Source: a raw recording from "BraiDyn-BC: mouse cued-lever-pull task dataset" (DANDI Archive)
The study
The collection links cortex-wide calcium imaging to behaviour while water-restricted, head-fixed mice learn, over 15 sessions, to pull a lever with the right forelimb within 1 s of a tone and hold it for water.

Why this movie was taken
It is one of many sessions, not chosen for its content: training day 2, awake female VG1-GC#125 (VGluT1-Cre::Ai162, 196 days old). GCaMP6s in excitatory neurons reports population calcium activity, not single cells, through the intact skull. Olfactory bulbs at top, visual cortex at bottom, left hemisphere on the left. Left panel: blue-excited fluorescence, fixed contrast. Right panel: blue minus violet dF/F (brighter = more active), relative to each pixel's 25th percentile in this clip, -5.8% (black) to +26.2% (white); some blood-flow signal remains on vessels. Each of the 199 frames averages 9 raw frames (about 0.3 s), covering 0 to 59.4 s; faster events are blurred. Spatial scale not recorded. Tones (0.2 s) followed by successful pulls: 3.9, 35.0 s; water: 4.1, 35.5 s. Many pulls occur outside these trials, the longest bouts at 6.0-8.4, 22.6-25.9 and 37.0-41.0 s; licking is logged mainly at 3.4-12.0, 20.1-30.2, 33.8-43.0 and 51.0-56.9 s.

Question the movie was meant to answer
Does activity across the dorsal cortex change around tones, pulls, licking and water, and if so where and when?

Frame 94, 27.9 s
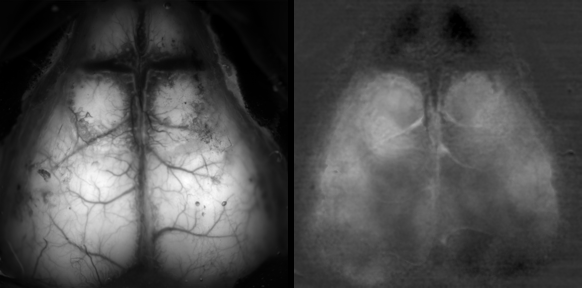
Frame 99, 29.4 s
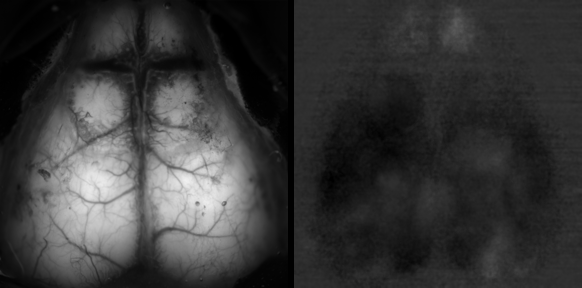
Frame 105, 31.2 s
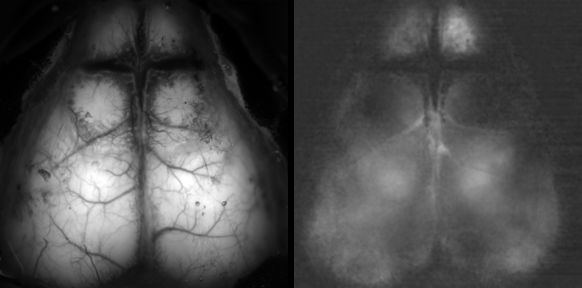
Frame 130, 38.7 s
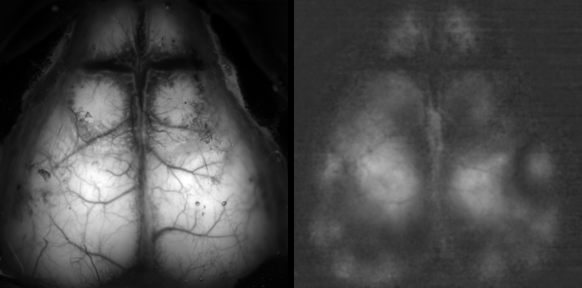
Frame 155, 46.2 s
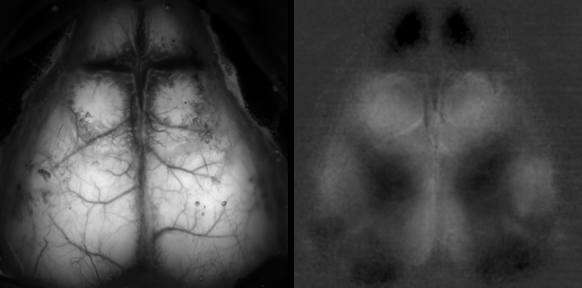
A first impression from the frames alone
Compact focus encircled by a dark annulus, on one side only. Seen: at 38.7 and 39.0 s, during the long pull bout, a small right lateral focus sits inside a ring darker than both the focus and the tissue outside it. The left hemisphere has no matching ring. A focus at nearly the same site stands out at 8.4 s and joins a lateral band at 20.4 s, without an obvious ring. The notes mention the focus but not the dark surround. Inference: one small body-part representation (lip, jaw or whisker pad) may be driven while its neighbours are suppressed, which is lateral inhibition at mesoscopic scale. A vascular steal-like or residual blood signal could also make a dark ring.

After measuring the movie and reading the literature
A touch-map hotspot beside a quieter cortical gap
In one mouse, a small patch on each side of the sensory cortex sometimes lights up next to a quieter strip that is often there without it, which can look like a dark ring but is neither one-sided nor good evidence that the patch inhibits its neighbours.

The tests that would settle the cause (face video, touch mapping, inhibitory-cell signals, full-rate violet data) could not be run, so mechanism and body part remain untested. What follows concerns one mouse and mainly one clip.

The spot and the darker gap beside it are real. At 38.7 s the signal falls from 7.0% at the centre to 1.0% about 25 pixels out and rises to 3.2%. Uncorrected blue shows the same shape and the estimated violet change does not. Averaging or the percentile baseline would not create it: within two frames the ring gains 2.6% while the focus loses 1.8%. The site is unusual, passing the ring index in 25 frames against at most 14 at 370 control sites.

Three parts of the description fail. The ring is open laterally, where the signal fades into dim off-brain pixels. It is not one-sided: a mirror-image left patch follows the right one (r = 0.94), with its own trough, 11.7 to 7.6 to 11.2% at 37.8 s. And it is neither confined to two frames nor typical of pulling: the right index exceeds 1.5 in 5 of 18 pull bouts and 2 in only 2 of 18.

Lateral inhibition is not supported. The decisive count is that the gap appears in 97 frames, and in 59 of these the focus is absent; of 57 focus frames only 25 have the gap. The two contrasts are barely related (r = -0.25). The gap is also not below its usual level (34th-39th percentile). I withdraw one argument: ring and focus do rise together (partial r = 0.82), but so do control sites (median 0.88), so this says nothing about inhibition.

The simplest reading is a patchwork body map. A lateral patch and the limb area are separately active, with quieter cortex, perhaps whisker representation, between them; when both are on, the gap looks like a ring. Body-part names are inference.

Evidence against this reading remains. Through 37.5-39.0 s the ring is lower than focus and outside predict; the six-frame mean is -2.49 SD, p = 0.006 by phase randomisation, at a site chosen after the fact. Between 36.9 and 38.7 s it lost 6.6% against 4.3% in the focus. A selective quietening in that bout is possible, through inhibition or merely less whisking.

The same mouse shows it more weakly on day 9 and briefly at rest; one of three other mice has two left frames, at unregistered sites. The nearest paper opened, PMC8285666, describes focal whisker responses followed by orofacial suppression. The source reports pull-linked somatosensory activity but, in the passages read, no ring.

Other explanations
1. Lateral inhibition by the focus, about 0.12. For: the sustained low residual at 126-131 and the selective drop from 124 to 130. Against: gap and focus occur largely independently (59 of 97; 25 of 57; r -0.25), and no fall below usual level. Positive ring-focus coupling (partial r 0.82 right, 0.78 left) is NOT evidence against it: 370 control sites give a median of 0.88 and 31% are as low, as light spread would. Peak residual -2.84 SD is not evidence for it: 36% of control sites reach it. Excitatory GCaMP cannot show inhibition directly.
2. Whisker cortex quietening on its own (less whisking or touch) in this bout, about 0.08 as a distinct account; fits the selective drop; untested without face video.
3. Vascular steal or residual blood signal, about 0.03: present in raw blue, no ring in estimated violet; full-rate violet was not available.
4. Display, averaging, baseline, damping or motion, about 0.02 for the medial trough. Averaging 9 frames (0.3 s) blurs timing but cannot make a spatial ring lasting seven frames. The 25th-percentile baseline cannot explain it: from frame 131 to 133 ring +2.6 while focus -1.8, a difference independent of baseline. Depth and light spread are mixed by wide-field projection, which would fill a trough, not dig one. Brain edge and damping do produce the lateral closure.

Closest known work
Nearest: PMC8285666 (opened, passages): wide-field imaging in mice, two focal whisker responses (wS1, wS2), then a transient decrease in orofacial sensorimotor cortex. Same: focal somatosensory activity with a quieter neighbouring territory. Differs: whisker-evoked, trial-averaged, area-wide and task-related, not a ring. Left as new: only that a focus and a quieter gap co-occur in single pull bouts in this mouse.
PMC12307678 (opened): same dataset; pull-linked areas recover at different rates; no focus-surround in passages read.
PMC3389675 (opened, passages): review of surround suppression in barrel cortex, origin unresolved; whisker and single-neuron scale.
PMC11002944 (opened, passages): GCaMP activation then depression after microstimulation or visual stimulation in visual cortex; artificial drive, other area.
PMC10097678, PMC9671502 (not opened, search text only): forelimb proprioception map; cortex-wide activity around self-initiated lever pulls.

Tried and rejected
First ring detector locked onto midline vessels and the second returned zero events even at the visible case; both discarded. A third found the visible case (2.9-3.0 at frames 130-131). One script failed on empty bins and was rerun. Some detector hits in other movies looked unlike this one, so counts at the fixed sites were preferred. The positive partial correlation was first read as evidence against inhibition; control sites showed it is ordinary, so that argument was withdrawn, as was the peak residual as evidence for it. Not done: full-rate blue/violet profiles, atlas registration, face video.

